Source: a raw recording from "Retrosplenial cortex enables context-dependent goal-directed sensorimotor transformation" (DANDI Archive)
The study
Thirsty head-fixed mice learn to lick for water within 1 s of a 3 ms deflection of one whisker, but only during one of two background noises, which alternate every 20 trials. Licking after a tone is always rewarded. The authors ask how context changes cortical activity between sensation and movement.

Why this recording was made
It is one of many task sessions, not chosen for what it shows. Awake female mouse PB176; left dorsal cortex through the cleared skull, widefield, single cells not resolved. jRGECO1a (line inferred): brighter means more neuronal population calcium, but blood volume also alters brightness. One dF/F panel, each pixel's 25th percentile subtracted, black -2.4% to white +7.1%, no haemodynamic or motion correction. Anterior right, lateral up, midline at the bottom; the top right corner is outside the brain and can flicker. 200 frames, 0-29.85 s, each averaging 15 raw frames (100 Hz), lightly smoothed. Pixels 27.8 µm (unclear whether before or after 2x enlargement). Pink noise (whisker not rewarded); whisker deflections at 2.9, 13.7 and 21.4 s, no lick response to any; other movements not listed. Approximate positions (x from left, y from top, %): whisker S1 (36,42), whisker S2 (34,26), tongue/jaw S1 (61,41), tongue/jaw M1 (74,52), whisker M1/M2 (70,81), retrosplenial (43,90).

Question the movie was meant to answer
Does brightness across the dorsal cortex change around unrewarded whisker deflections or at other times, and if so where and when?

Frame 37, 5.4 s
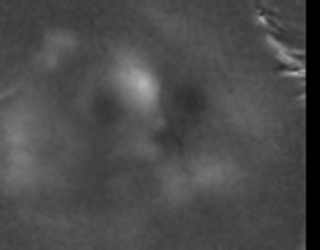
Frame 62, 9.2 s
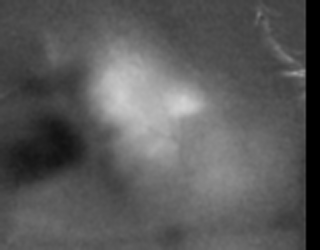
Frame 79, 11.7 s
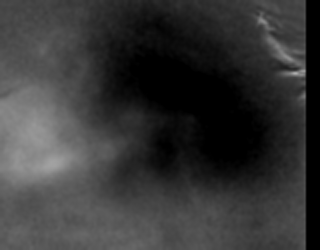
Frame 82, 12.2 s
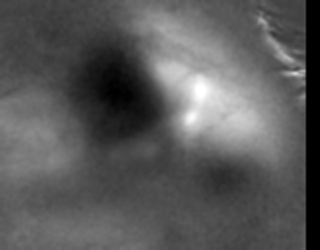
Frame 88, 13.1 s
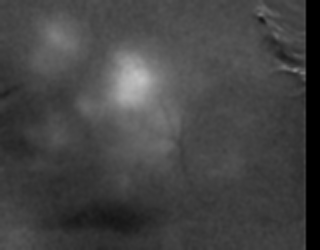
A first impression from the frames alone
Unrewarded, lick-free whisker touch is followed each time by a small caudal whisker focus and then a larger limb and motor wave. Seen: all three deflections were followed within about 0.3 s by a rise at the same caudal whisker S1 site and near S2. A larger limb rise of 4-5%, some whisker-motor activation and a brain-edge shift came with or soon after it. The limb wave is larger than the focal response, and at 13.95 s it is the broadest activation of the movie. Known: single-whisker deflection evokes paired S1/S2 foci. Inference: the touch may trigger a whole-body or arousal reaction even when it earns nothing and no lick follows. If so, widefield context comparisons could mix sensory propagation with non-lick movement. Limits: n=3, the 21.4 s climb began before touch, and similar waves occur without touch (6.4, 16.4, 20.6, 28.2 s).

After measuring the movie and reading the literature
Limb-area activity after ignored whisker touch, one mouse
In one mouse, all 5 whisker flicks examined (4 without a lick) were followed by brightening in whisker cortex and then, within about 50-170 ms, in a broad patch probably representing limbs or trunk, but 3 of 3 ignored flicks in two other mice did not show this.

The cause of this pattern is untested: no body video, movement-matched trials or 100 Hz data were available.

What is seen is a sequence. A single-whisker flick normally excites barrel cortex and S2. In this movie all three unrewarded, lick-free flicks were followed by S1/S2 brightening and then by a broad medial patch, where limb or trunk S1 should lie. Averaged over the three, the focus gains 2.2% and the patch then gains 3.3%. Limb half-rise follows S1 by about one 150 ms frame each time. Random triples of moments rarely give such mean rises (S1 p 0.006, limb 0.004).

Several measurements weaken the first description. Limb clearly exceeds the focus in 2/3, whisker motor cortex joins clearly in 2/3, and the brain edge shifts above threshold in 2/3, once after the limb peak. At 21.4 s whisker cortex was already climbing and rose hardly more than the whole field; that onset map also does not resemble the other two. Larger limb peaks occur without touch.

Across movies the conjunction follows 5/5 touches in mouse PB176, four without a lick, against 3-4% of background frames. It follows 0/3 no-lick touches in two other mice, 1/1 touch before a lick in a fourth, 0/8 no-stimulus trials and 0/1 tdTomato touch. Thresholds were set after viewing these movies. The claim therefore covers one mouse.

Each frame averages 15 raw frames, so lags below a frame are uncertain and S1-S2 order cannot be resolved. Averaging does not reverse one-frame orders. The subtracted percentile is constant per pixel and cancels in differences. Uncorrected blood and motion may inflate amplitudes, and a three-touch excerpt cannot give a rate.

I favour a touch-triggered body reaction or arousal twitch (about 50%): the patch also activates without touch, sometimes with edge motion, and then usually together with S1 (6 of 9 events). But edge motion tracks it weakly, and one spontaneous event has the same delay as a touch. Direct medial spread from barrel cortex (about 30%) remains a strong rival; a preprint places such spread before movement on Go trials.

The source paper reports the S1/S2 response and focuses on 120 ms; I found no limb wave in the passages read. The nearest known result is that sounds evoke body movements which predict apparent sensory activity. What is left as new is a touch and limb-area example in one mouse, with movement still unmeasured.

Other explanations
1. Spread from barrel cortex or a late sensory component without movement: about 30%. FOR: limb lags S1 in 5/5 PB176 touches (0.3-1.1 frames); at 2.9 s no edge shift above threshold; PMC13733777 places medial propagation before movement on Go trials. AGAINST: limb rise equals or exceeds S1 in 5/5 (up to 9.2 versus 3.4%); that preprint finds less spread for ignored stimuli; the patch fires without touch.

2. Covert or suppressed lick preparation: about 8%. FOR: the two lick trials have similar early maps. AGAINST: tongue/jaw rises not consistent (p 0.21, 0.74).

3. Coincidence with ongoing activity: about 8%. FOR: S1 already climbing at 21.4 s and, in the sister movie, at 12.6 s (-1.7 to -0.9% before touch); ROIs and thresholds chosen after viewing; single rises only at the 90th-96th percentile. AGAINST: 5/5 versus 3-4% of background frames.

4. Blood or motion artefact: about 4% for the whole sequence. FOR: whole-field rises of about 1.9% at 13.7 and 21.4 s, with edge motion, may inflate amplitudes. AGAINST: little whole-field rise at 2.9 s (0.09%); 0/1 touch and 0% of frames in the tdTomato movie, though that is one touch in another mouse.

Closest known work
Nearest by explanation: PMC9905016 (opened): sounds evoke small stereotyped body movements that predict apparent sensory activity in visual cortex. Left as new: a touch, limb-area case, in one mouse, with movement itself unmeasured.
PMC13313688 (source, opened): same task and S1/S2 response; 120 ms window; no limb wave in passages read.
PMC13326863 (opened): whole-body twitches accompany spontaneous and tone-triggered whisking (onset 67-100 ms); auditory cortex, no touch.
PMC13733777 (opened): Go and NoGo whisker stimuli spread medially, less for NoGo, placed before movement on Go trials; nearest for the rival.
PMC8285666 (opened): same laboratory; widefield increase including limb/trunk areas in the delay, selective to expert hits; activity in quiet hit trials more local. Differs: delayed and hit-selective.
PMC6086870 (opened): passive whisker puffs in awake mice; secondary response about 80 ms after the first, also in motor cortex; motor reactions not excluded.
PMC13346651 (opened): related whisker task; quiet trials chosen because movement drives activity; whisker movement about 30 ms after deflection in hits.

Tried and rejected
Pure artefact: unlikely (tdTomato 0/1 touch, 0% of frames). Chance: unlikely but not tested on held-out touches. Edge motion as proof of movement: too weak. Whole-map correlation of touches with spontaneous events: inconsistent (-0.46 to 0.81 for the three main-movie touches), and the three touches do not all match each other (0.68, -0.24, -0.12), so not used as support. All mice: rejected (0/3 no-lick touches in two other mice). Not run: body video alignment, movement matching, 100 Hz latencies, session-wide averages.

